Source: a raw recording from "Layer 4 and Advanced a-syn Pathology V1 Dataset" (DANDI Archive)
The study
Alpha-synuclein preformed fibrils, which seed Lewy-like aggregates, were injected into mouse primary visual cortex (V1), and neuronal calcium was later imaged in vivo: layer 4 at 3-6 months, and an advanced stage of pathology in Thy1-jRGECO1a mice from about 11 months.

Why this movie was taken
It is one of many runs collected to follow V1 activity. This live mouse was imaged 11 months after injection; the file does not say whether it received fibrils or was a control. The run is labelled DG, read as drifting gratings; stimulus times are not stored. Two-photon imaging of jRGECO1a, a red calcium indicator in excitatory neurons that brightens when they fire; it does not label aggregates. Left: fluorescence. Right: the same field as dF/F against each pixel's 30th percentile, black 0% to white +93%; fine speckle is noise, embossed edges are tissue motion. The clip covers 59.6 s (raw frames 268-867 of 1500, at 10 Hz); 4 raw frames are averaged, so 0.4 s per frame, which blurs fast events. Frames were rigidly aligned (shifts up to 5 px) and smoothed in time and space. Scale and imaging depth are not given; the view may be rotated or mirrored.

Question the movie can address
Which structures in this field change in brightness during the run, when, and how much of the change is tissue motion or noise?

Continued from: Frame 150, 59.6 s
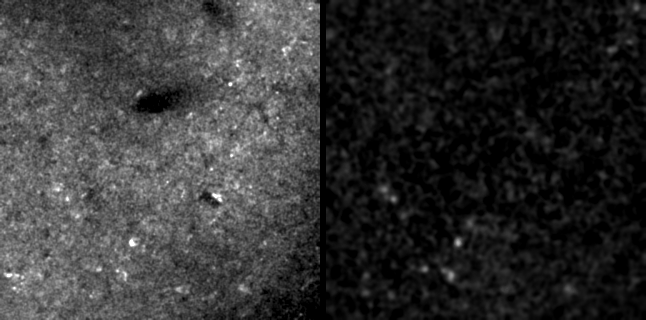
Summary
In this mouse's visual cortex, excitatory neurons carry jRGECO1a, which brightens as firing admits calcium and dims as calcium is cleared. Three states can be told apart. In the usual plane (roughly 3-12, 15-20, 33-40, 43-46 and 48.4-59.6 s) the neuropil stays within about 8% of baseline and a few compact structures, probably small somata or dendrites, rise and fall on separate schedules. The structure below centre stays high until about 8 s. The lower-centre punctum recurs most: high at 15.2, 18.0-20.4, 32-35.6, 44.0 and 45.6-47.2 s, and at about half strength at 49-50, 54.4-56.0 and from 58.8 s, with dips between.

In short episodes (before about 2 s, and near 13, 21.5, 24-25, 32.4, 41.5 and 47.6 s) the cortex shifts in depth. Sharp baseline structures dim, often leaving holes in dF/F, and other soma-like profiles appear.

From about 25.6 to 31.2 s the plane is back close to usual, yet the neuropil stays 14-30% up and many cells are active, first one set and then another. This is the clearest broad activity in the clip. It declines by 33.2 s.

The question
Largely answered. Compact structures are well-supported sources of calcium change: the lower-centre punctum, the structures right of and below it (decaying by 50.8 s), the lower-right structure (48.0-54 s), the upper-left structure (12.4-13.6 s), the cell below the vessel (41.6-42.4 s) and the many cells of 25.6-31.2 s. They change separately while the vessel and fixed puncta hold.

Broad neuropil rises are a mixture. In the displaced view the neuropil ranges from about 13% (1.6 s) to about 30% (0.4 and 24.8 s) above baseline, so depth alone accounts for at most about 13 points and the rest is probably pooled calcium. At 23.6 s the rise even precedes the shift. Local brightening during a shift is less secure, because new cells enter the plane. Exact shares would need a depth record. Fine speckle is noise. Stimulus tuning and the effect of pathology are not addressed.

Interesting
1. Broad activity outlasts a displacement by about 6 s (25.6-31.2 s). Running shifts cortex by several microns in depth and raises activity in many V1 principal cells (PMC7318612), so a bout of running or arousal is a plausible cause. That is a guess; a grating could also contribute. The raised neuropil near the usual plane is fairly secure. Record running and pupil, and align to stimulus times over all 1500 frames.

2. Much the same displaced view returns: the far upper-right soma-like profile is bright near 0-1.6, 13.2, 21.2-21.6 and 47.2-47.6 s, and the one right of the vessel near 0-0.8, 13.2, 24.8, 41.2-41.6 and 47.2 s. The brain probably moves repeatedly to a similar depth, while differences between visits, as in the cell below the vessel (weak at 21.2 s, strong at 24.8 and 41.6 s), suggest real firing on top. Compare frames with a z-stack or an activity-independent fluorophore.

3. A compact spot near the lower left edge stays bright in raw fluorescence throughout yet shows no clear positive dF/F, although a spot right beside it flashes at 29.2-30.8 s. It could be lipofuscin, indicator in lysosomes, as described in Thy1-jRGECO1a mice (PMC6181368), or a cell with chronically high calcium. Confidence is low. Test its emission spectrum, then stain the same tissue for lysosomes and phosphorylated alpha-synuclein.

